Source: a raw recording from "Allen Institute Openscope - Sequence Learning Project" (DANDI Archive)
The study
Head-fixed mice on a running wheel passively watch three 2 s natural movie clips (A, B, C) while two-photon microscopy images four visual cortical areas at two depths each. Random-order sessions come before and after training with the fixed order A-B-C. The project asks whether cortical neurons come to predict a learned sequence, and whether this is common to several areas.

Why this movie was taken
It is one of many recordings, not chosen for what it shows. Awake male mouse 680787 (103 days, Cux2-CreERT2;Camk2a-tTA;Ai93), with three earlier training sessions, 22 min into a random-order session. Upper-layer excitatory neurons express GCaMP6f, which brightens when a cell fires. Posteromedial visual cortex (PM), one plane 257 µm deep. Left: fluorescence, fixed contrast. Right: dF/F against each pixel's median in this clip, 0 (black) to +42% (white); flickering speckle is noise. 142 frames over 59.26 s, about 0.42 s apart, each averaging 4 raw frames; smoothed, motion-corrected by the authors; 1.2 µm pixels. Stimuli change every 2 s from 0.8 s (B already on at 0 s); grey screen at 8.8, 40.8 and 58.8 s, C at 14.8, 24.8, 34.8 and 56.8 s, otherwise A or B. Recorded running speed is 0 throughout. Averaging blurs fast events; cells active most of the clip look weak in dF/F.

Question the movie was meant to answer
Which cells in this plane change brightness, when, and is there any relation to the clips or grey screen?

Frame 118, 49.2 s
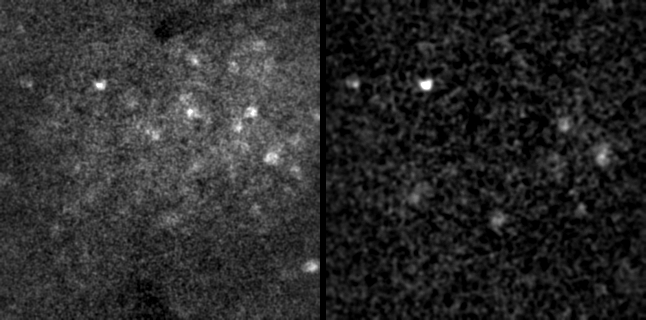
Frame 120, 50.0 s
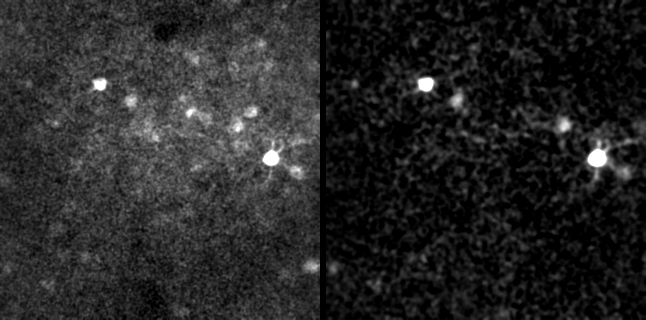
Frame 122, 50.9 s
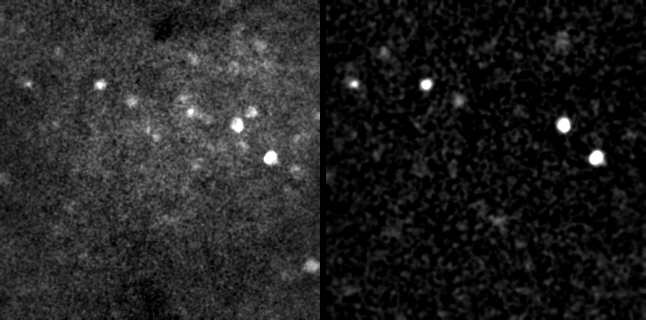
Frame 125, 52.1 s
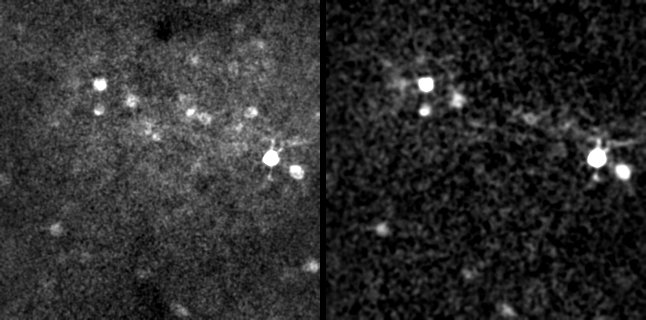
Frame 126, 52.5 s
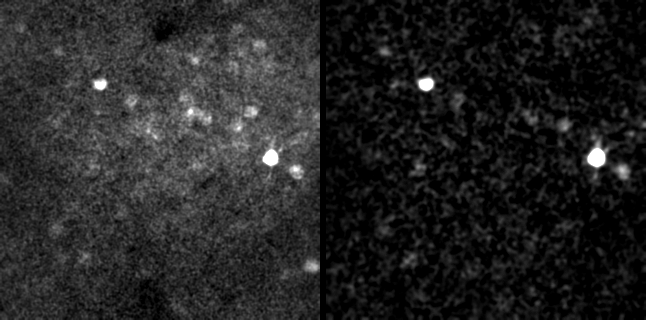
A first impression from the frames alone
Two PM groups fire in the same order over successive showings of A. Seen: the upper and ring-shaped neurons, roughly 220 µm apart, are prominent near 50.0, 52.1, 54.2 and 56.3 s, each 1.2-1.5 s into A. From the second showing on, an upper-left and a lower-left soma follow (52.5-53.0, 54.6-55.1, 56.7 s). The ring-shaped cell also rose weakly at 30.3 s, again about 1.5 s into A, well before this run. Inference: A may drive a chain of cells only in certain brain states, or the network may replay an internal sequence of about 2 s. Against simple tuning, the upper neuron was silent in seven earlier A showings. The 2 s clip and a 2 s internal rhythm cannot be separated within this run.

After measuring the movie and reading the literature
Same clip ignored, then followed by repeating pattern
In a resting mouse, a 2-second film clip left no matching pattern in this patch of visual cortex on seven earlier showings, then about half of 20 active cells repeated their timing over four back-to-back showings; the timing fits the clip, but why the cells began to respond is untested.

What could not be tested comes first: no pupil, gaze or face data were available, and the effect rests on one run of four showings. The cause of the switch described here is therefore unknown.

What is seen: in the last 12 s, posteromedial visual cortex of a stationary mouse changes to a regular pattern. Over four back-to-back showings of clip A, the upper and ring-shaped neurons brighten together at 50.0, 52.1, 54.2 and 56.3 s, visible in unsaturated pixels. Two left-side cells follow about one frame later. Of 20 active cells, 10 fire at the same phase in at least three of four cycles, against 4 expected. The population repeats at a five-frame lag (correlation 0.41, beyond all shuffles), also without the two brightest cells. Seven earlier A showings, four of them back to back, show no such pattern.

The first reader saw this correctly, with corrections. Upper and ring cells have no order between them, and the ring cell's early event in A is outdone by one in B.

Could the processing have made it? Averaging to 0.42 s hides any order within a frame and turns a 2.0 s period into an apparent 2.1 s spacing; a calibrated estimate gives 1.96-2.05 s, the clip length. Neither averaging nor contrast can produce phase-specific cells that repeat. Motion, duplicates and flashes do not explain it, and the event frames show no focus change; a slight slow drop in structural match (0.92 to 0.90) remains across the run. A 59 s excerpt may also have caught a rare run by chance.

So the clip probably sets the timing. What lets these cells answer is less clear. Activity of the field is highest in the effective showings, and in all six movies same-clip showings look more alike than different-clip ones. But with activity and similarity taken from separate cells, the dependence on activity is only suggestive: 3 of 6 movies reach the smallest possible p (0.08), and one reverses. Other cells were busy in two of the ineffective A showings and nearly silent in the effective ones. The change is thus a switch of ensemble, not a general rise, which fits a network state or a change of gaze about equally.

Against pure clip drive: two followers fire in grey at 59.3 s without the upper cell, two run cells start in the preceding B, and the full pattern was absent from both other same-mouse movies, apart from a fragment in 1 of 10 A showings.

The kind of effect is known: encoding in resting mice varies over seconds with arousal, PM included (PMC12021030), and movie responses are timed episodes with variable gain (PMC8397750). What is left is a clear cellular example. Aligning gaze and pupil to every A showing of the session would decide the cause.

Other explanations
1. Gaze or eyelid change bringing A's content onto these cells' receptive fields. Fits the abrupt switch of ensemble as well as a network state does. Untested, no eye data. About 30%.
2. Internal 2 s sequence or replay. For: both followers fire again at 59.3 s in grey without the upper cell; the upper cell fired in grey at 9-11 s a week later; two run cells begin before A. Against: period equals the clip, leaders end with A. About 10%.
3. Small focus shift revealing a different set of cells at 47-59 s. For: static-structure match falls from 0.92 to 0.90. Against: a 1 px lateral shift lowers it more (0.89) and another day's plane gives 0.88, and it could not create 2 s timing. About 5% as cause of the switch.
4. Build-up over repeats of A. Against: four A in a row at 26.8-34.8 s gave nothing. About 3%.
5. Epileptiform events of Ai93 lines. Against: sparse cells at different phases, no matching background flash; this genotype 1/7 mice. About 1%.
6. Display, splice or processing artefact. About 1%.

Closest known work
Nearest: PMC12021030 (opened, passages). Neuropixels in stationary, passively viewing mice, VISpm included: multi-second arousal-linked spiking cascades raise and lower visual encoding. Same: resting animal, seconds-long variation in encoding, PM. Differs: images and gratings, spikes, many trials, pupil measured. Left as new here: one cellular example of the same movie clip going from no pattern (7 showings) to a repeating pattern (4 showings), state unmeasured.
PMC8397750 (opened, passages): V1 two-photon; movie responses are episodes fixed in movie time with variable gain. Differs: V1, gain change over weeks.
PMC9481246 (opened, passages): similarity of responses to movie repeats versus pupil size. Differs: Neuropixels, drift question.
PMC8967903 (opened, passages): better decoding and reliability during running; found no pupil effect on decoding in stationary periods, which speaks against an easy arousal account.
PMC9020820 (opened, passages): locomotion changes dLGN movie responses and lowers reliability.
PMC5604087 (opened, passages): epileptiform events in Ai93 lines.
PMC10849505 (abstract only): sequence learning and timing in V1.

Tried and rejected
Two groups firing in order: only leader-to-follower order holds; ring and upper cells are simultaneous at this sampling.
A 2.1 s internal rhythm suggested by constant 5-frame spacing: rejected, a 2.0 s period sampled at 0.42 s gives this estimate.
All 20 active cells repeat: narrowed to 10-11 of 20.
Global activity as the gate: not sufficient.
Axial motion at the event frames: not found.
Full pattern on other days: not found, though the same match detects the run itself.
V1 A-A-A in another mouse: weak, lag-5 p=0.002 but p=0.10 after choosing the best lag.
Ring soma trace: discarded, it clips.
One last search was refused, quota used.

